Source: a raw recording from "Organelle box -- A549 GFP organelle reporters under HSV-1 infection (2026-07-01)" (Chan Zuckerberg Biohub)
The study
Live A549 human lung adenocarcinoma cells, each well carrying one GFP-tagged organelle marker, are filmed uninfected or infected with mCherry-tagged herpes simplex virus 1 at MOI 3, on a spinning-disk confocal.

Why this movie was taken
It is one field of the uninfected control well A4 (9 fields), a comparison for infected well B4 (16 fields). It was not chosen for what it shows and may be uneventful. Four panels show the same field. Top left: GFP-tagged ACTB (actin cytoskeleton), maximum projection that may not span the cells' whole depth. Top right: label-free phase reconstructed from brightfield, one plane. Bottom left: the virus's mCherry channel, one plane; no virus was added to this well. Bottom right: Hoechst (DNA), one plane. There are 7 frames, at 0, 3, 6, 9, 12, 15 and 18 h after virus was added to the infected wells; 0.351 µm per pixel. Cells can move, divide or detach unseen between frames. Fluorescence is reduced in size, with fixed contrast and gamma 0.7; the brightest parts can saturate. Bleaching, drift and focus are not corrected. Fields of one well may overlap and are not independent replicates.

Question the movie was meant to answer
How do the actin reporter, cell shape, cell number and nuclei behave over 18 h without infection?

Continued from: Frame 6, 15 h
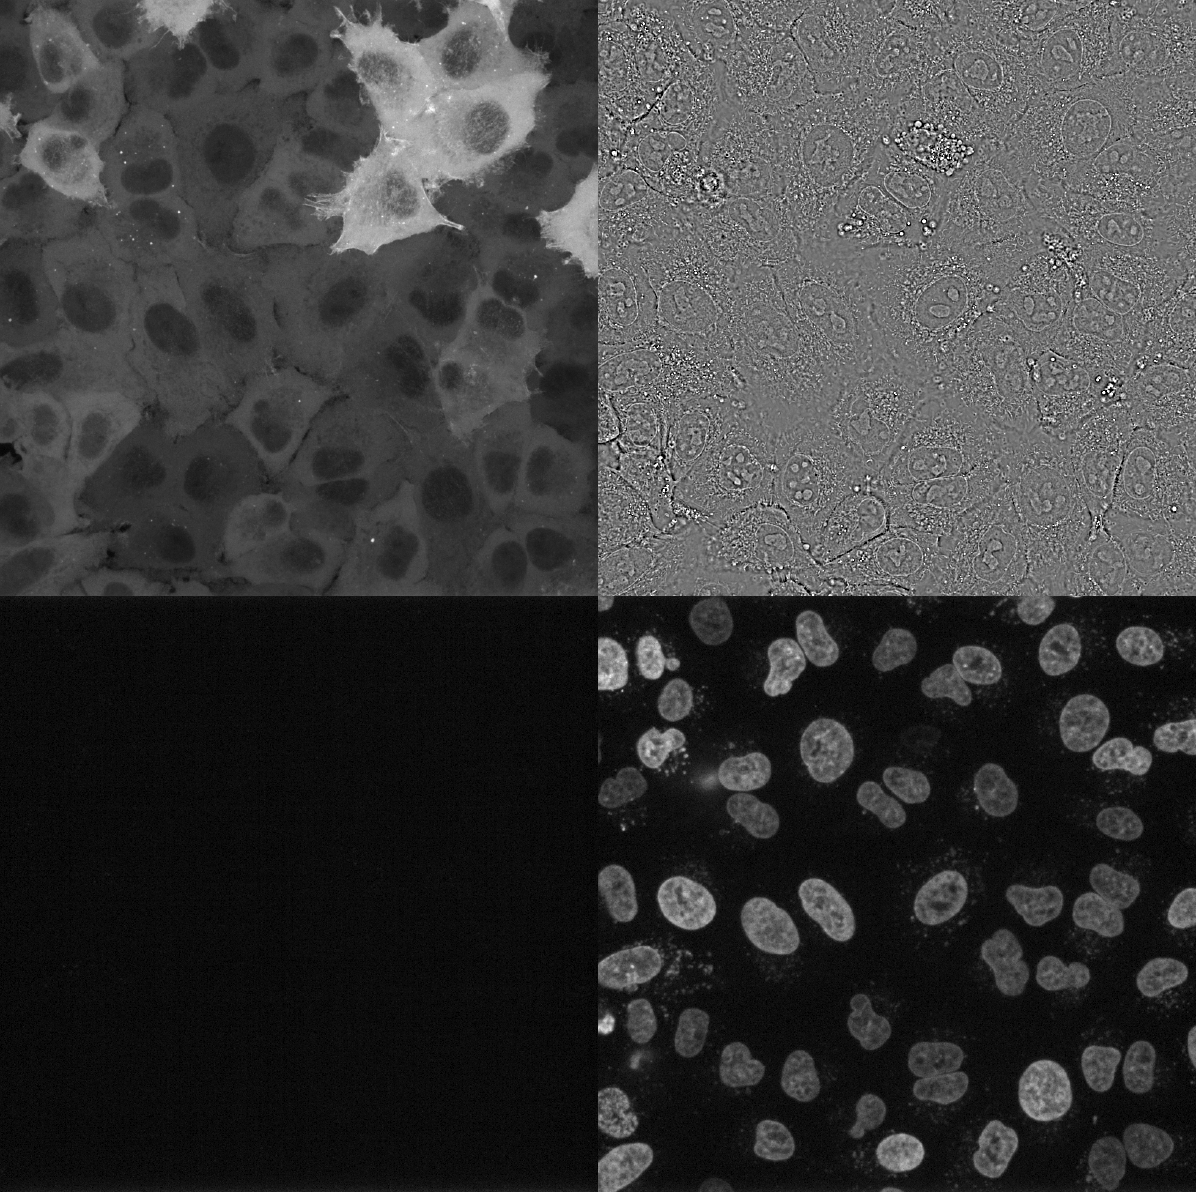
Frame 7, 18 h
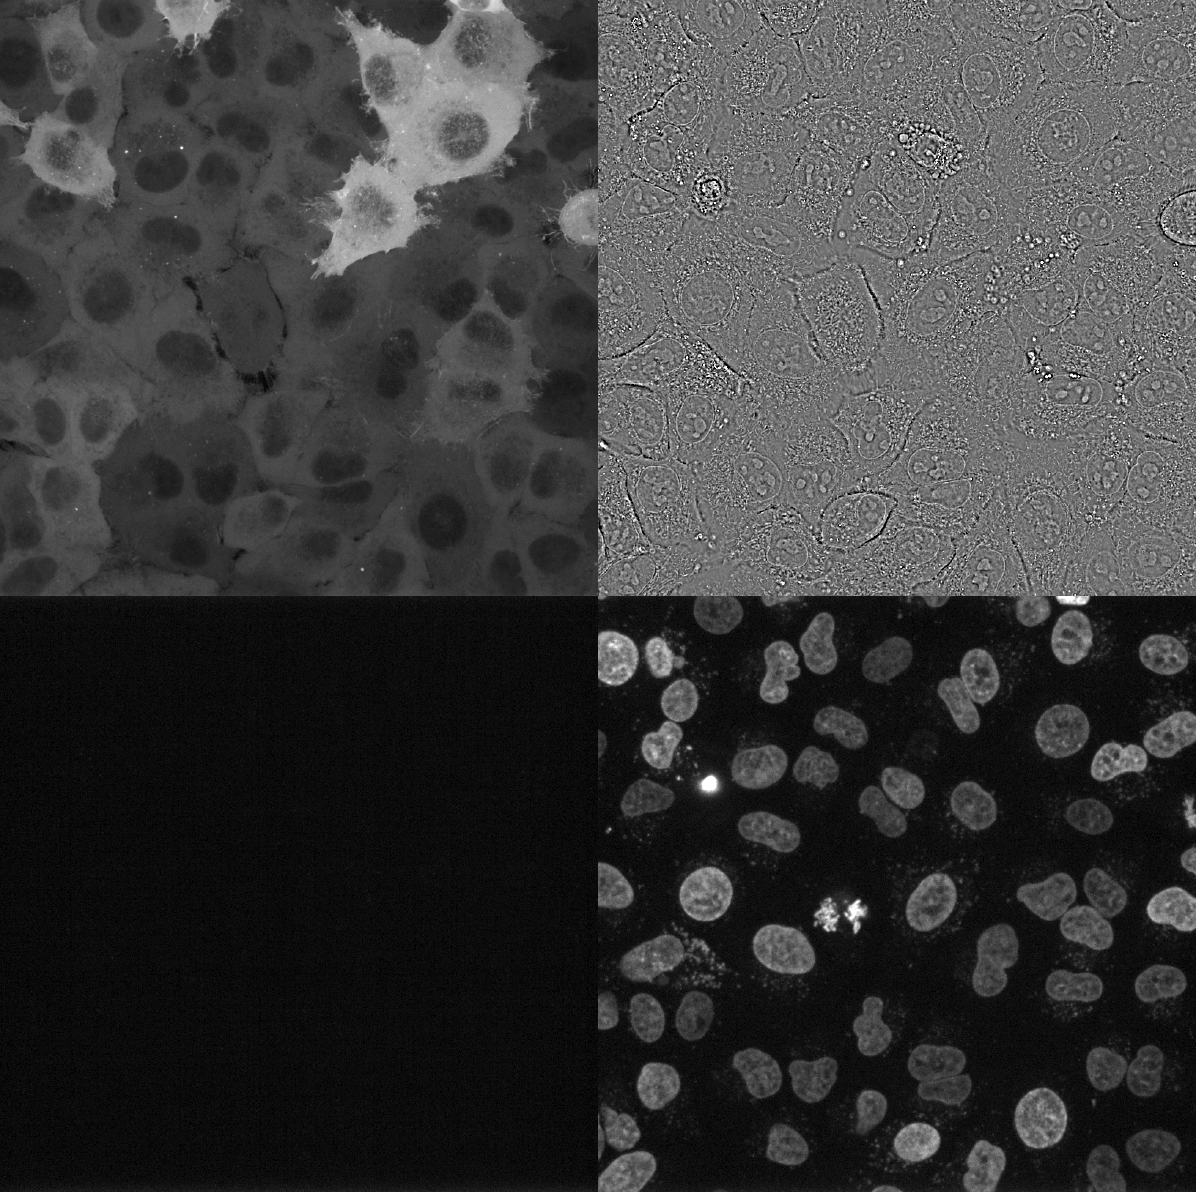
Cells are still entering and completing mitosis at 18 h, although the sheet is nearly continuous. In the central cell, an elongated interphase nucleus has given way to two bright, ragged chromatin masses about 10 µm apart: probably anaphase, though a prometaphase chromosome ring cut in section is possible. Its nuclear GFP-ACTB shadow has gone, apart from faint dips over the chromosomes, consistent with nuclear envelope breakdown. Its margin has drawn back, leaving fibre-bridged gaps, but it has rounded only partly. At the right edge, a spread high-reporter cell has become round with bright, ragged chromatin, also probably mitotic. Between the upper islands, one large nucleus has been replaced by two smaller ones in flattened cells, probably daughters.

A compact, intensely Hoechst-bright body now lies in focus in a round, granular object with little GFP-ACTB, which favours a dead cell with pyknotic chromatin. It is probably not a new death: a blurred Hoechst haze has accompanied the same left-side high-reporter cell in every frame, so the body was apparently carried out of focus until now. The faint nucleus persists and mCherry stays dark. This baseline therefore combines continued proliferation, lobed nuclei and an apparently old dead cell, with no clear new death in view.

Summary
A549 cells adhere and spread by turning over actin. They round up for mitosis, then respread and join their neighbours. At 0 h the islands were subconfluent and contained at least one rounded cell with a metaphase-like chromosome bar. By 3 h two flattened cells had replaced it, so cortical rounding had given way to respreading. Further probable divisions appeared in every interval. Some went from a flat cell to two flat daughters in under 3 h (by 6 h and 15 h). Added daughters, spreading and probably migration closed most gaps by 9 h, and the sheet was almost continuous by 15 h. Crowding had not stopped the cycle: at 18 h a central cell held two ragged chromatin masses and had largely lost its nuclear GFP-ACTB shadow, and a right-edge cell had rounded. One compact, Hoechst-bright body at 18 h was probably a dead cell; a haze in its place in earlier frames suggests it was there from the start. Lobed nuclei were common among recent daughters and persisted in some cells. mCherry stayed dark.

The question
The movie answers the question partly. Nuclei in view rose from roughly 36 to 67 (0 and 18 h, counting those cut by the edge), and repeated one-to-two replacements (6, 9, 12, 15 and 18 h) show that division contributed; migration into the field was not separated from it. Cell-free area fell from about 32% to under 1% as cells flattened and joined, apart from mitotic rounding and local retraction. GFP-ACTB stayed largely diffuse, with brighter or spiky margins; its typical level fell only about 10%, which bleaching could explain, and filament content cannot be read from it. Most nuclei stayed oval or lobed, with mitotic figures and probably one pyknotic body. An undivided nucleus lost nearly half its Hoechst signal by 9 h, so dimness alone does not mark a daughter. Two other fields of this well also gained nuclei (automated counts 43 to 76 and 41 to 55), whereas one infected field went from 42 to 35 while its cell-free area grew from 20% to 52%. Frames 3 h apart cannot give division timing or death rates, and fields of one well are not independent replicates.

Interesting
1. High-reporter cells keep spiky margins within the nearly continuous sheet (15 and 18 h), while many low-reporter neighbours look smooth. Excess actin or weaker contact inhibition could cause this, but dim protrusions may simply be invisible. The observation is firm, the cause is not. Test: phalloidin and E-cadherin staining in cells sorted by expression.

2. One granular cell keeps a very faint nucleus from 6 to 18 h after apparent mitotic arrest or delay. Its Hoechst signal fell more than fivefold between 3 and 6 h and kept falling, while a sharp nuclear outline at 6 h and a lasting GFP-ACTB shadow argue against defocus. Dye efflux is possible, since a Hoechst-excluding side population of A549 cells is enriched in ABCG2 (PMC2234429, PMC6000669); chromatin loss is an alternative. Its persistence is fairly sure, its cause unknown. Test: z-stacks, an ABCG2 inhibitor, and DNA staining after fixation.

3. Hoechst puncta surround many nuclei, strikingly in a left-side cell at 15 and 18 h. They could be dye in lysosomes, mitochondrial nucleoids, or, less likely, mycoplasma. The puncta are clear, their identity is not. Test: LysoTracker and TFAM co-labelling, and mycoplasma PCR.

